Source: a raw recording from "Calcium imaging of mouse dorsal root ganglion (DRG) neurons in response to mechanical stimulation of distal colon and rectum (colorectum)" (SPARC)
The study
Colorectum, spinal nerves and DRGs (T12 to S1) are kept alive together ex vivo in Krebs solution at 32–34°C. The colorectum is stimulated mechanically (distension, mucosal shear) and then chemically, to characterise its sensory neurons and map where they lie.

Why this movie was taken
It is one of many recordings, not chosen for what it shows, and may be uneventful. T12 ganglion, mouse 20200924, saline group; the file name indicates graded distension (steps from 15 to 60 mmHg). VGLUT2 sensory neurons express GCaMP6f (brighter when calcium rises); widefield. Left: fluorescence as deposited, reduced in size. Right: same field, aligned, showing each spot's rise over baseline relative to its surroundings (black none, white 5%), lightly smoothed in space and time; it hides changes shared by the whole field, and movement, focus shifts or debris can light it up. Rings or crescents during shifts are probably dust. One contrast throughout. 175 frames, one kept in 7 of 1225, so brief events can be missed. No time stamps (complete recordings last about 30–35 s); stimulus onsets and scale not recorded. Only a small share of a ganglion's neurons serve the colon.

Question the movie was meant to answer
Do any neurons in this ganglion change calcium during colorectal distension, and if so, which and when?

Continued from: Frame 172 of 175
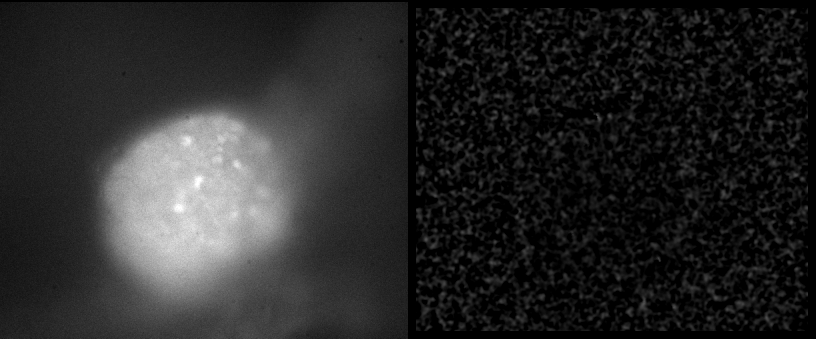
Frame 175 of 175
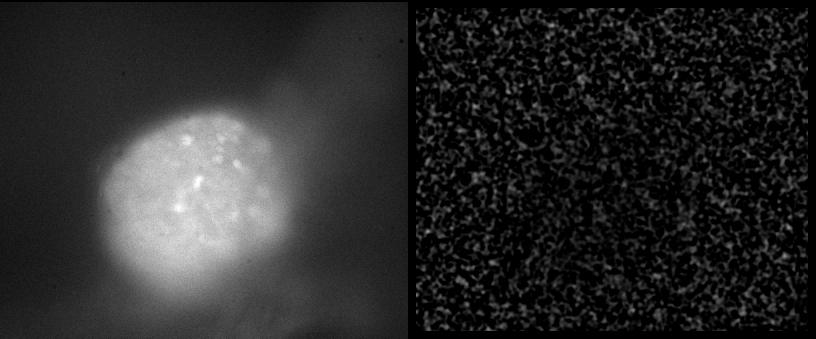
The neuron beside the nerve-like band stays faintly raised as the recording stops, so its last small transient is cut off before it clears. Its patch keeps about the same strength from frame 172 to 175, but the speckle strengthens at 175, outside the ganglion at least as much as inside, so the last frame adds little. That general strengthening is not a population of neurons firing together, and probably reflects less smoothing in time at the recording's end. The tiny speck at the upper margin persists through 174 without filling a cell body, as slight movement would predict.

The flank neuron ends silent, so its two bursts between about frames 34 and 55 remain the only strong calcium responses. Each rose and fell within one soma, which fits spikes reaching a single cell body rather than a change in the whole ganglion. The other neuron's few small, scattered rises look more like irregular firing than a graded response. So few active cells are plausible where few neurons serve the colon, but without stimulus times either could be distension-evoked or spontaneous. Lack of signal elsewhere does not prove that other neurons are insensitive to stretch.

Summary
Spinal sensory neurons in the T12 ganglion send endings to peripheral organs, and a few should reach the colorectal wall. Known work shows that stretch can open mechanically gated channels there. If spikes reach the soma, voltage-gated channels admit calcium, which GCaMP6f reports.

One neuron, on the flank opposite the nerve-like band, convincingly did this. Assuming 30–35 s for the recording, its calcium rose from frame 34 (about 6–7 s), peaked around 36–37 and had fallen to about a quarter of its peak by 40. A stronger response began around 41, dipped slightly near 46, peaked at 48–49 and had nearly cleared by 54–55 (about 9–11 s). This probably reflects a short burst, then harder firing before calcium was fully cleared. The neuron then stayed quiet for 20–23 s.

A second neuron, beside the band, was probably active too, but weakly. Brief, faint rises of about 1% returned to one spot around frames 11, 23, 32, 45, 64, 119, 123 and 172. No other place in the field recurred so often, and a companion recording of this ganglion shows a clear neuron flashing there.

Other faint patches did not recur in this way. Small edge specks and crescents, often matched at dust, fit slight tissue movement. The conspicuous somata never showed a whole-cell rise.

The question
The movie answers this partly. One neuron clearly changed calcium, twice: frames 34–38 show the first rise and fall, 41–51 the second response, and 52–55 its clearance. Frames 1 and 74 show the quiet before and after. A thin crescent beside the soma at frames 40–41 is probably movement, but the soma-sized signal strengthened after it weakened. A second neuron very probably changed calcium, in small rises best seen at frames 32, 45, 64–65 and 123.

Whether distension drove either neuron cannot be decided, because stimulus onsets are missing and spontaneous bursts could look the same. The second neuron's rises are scattered before, during and after the flank neuron's activity, which argues against a simple graded response. The flank neuron showed nothing in the companion distension recording; it may not have fired, or may have been out of focus. Weak, deep or very brief responses could be missed elsewhere, so the rest cannot be called insensitive.

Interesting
1. The flank neuron's second response was stronger and longer than the first, about 10% against 5–6% over its surroundings. Rising stretch, sensitisation of the ending or irregular spontaneous bursting could explain this; calcium left from the first probably added a little. I am confident of the difference, not its cause. Repeated steps with a synchronised pressure trace and a no-stimulus control would separate these.

2. That neuron fell quiet quickly and stayed so. In a related study of lumbosacral ganglia, pressure rose in 5 s steps and low-threshold afferents fired at every one (PMC6513768); this cell was active for about 4 s only. Splanchnic muscular afferents, which have their somata in thoracolumbar ganglia, adapt faster than pelvic ones (PMC6288476), so rapid adaptation is possible, but the stimulus may simply have ended. The silence is fairly sure, adaptation a guess. Long holds at constant pressure, with single-fibre recording of spikes, would test it.

3. Neither active neuron was conspicuous at rest, while the brightest somata stayed flat. Resting brightness may reflect expression, depth or autofluorescence rather than activity, or those cells may serve other organs. I am moderately sure that brightness did not predict activity here, but two cells are little evidence. Colonic retrograde tracing plus a final potassium challenge would show which bright cells are viable and colon-projecting.

4. The neuron beside the band fired sparsely and irregularly, in this recording and the companion one. Spontaneous firing, gut contractions or stretch could drive it, and I am fairly sure only that it is a cell. Focusing on it during a no-stimulus period, then during timed steps, would decide.

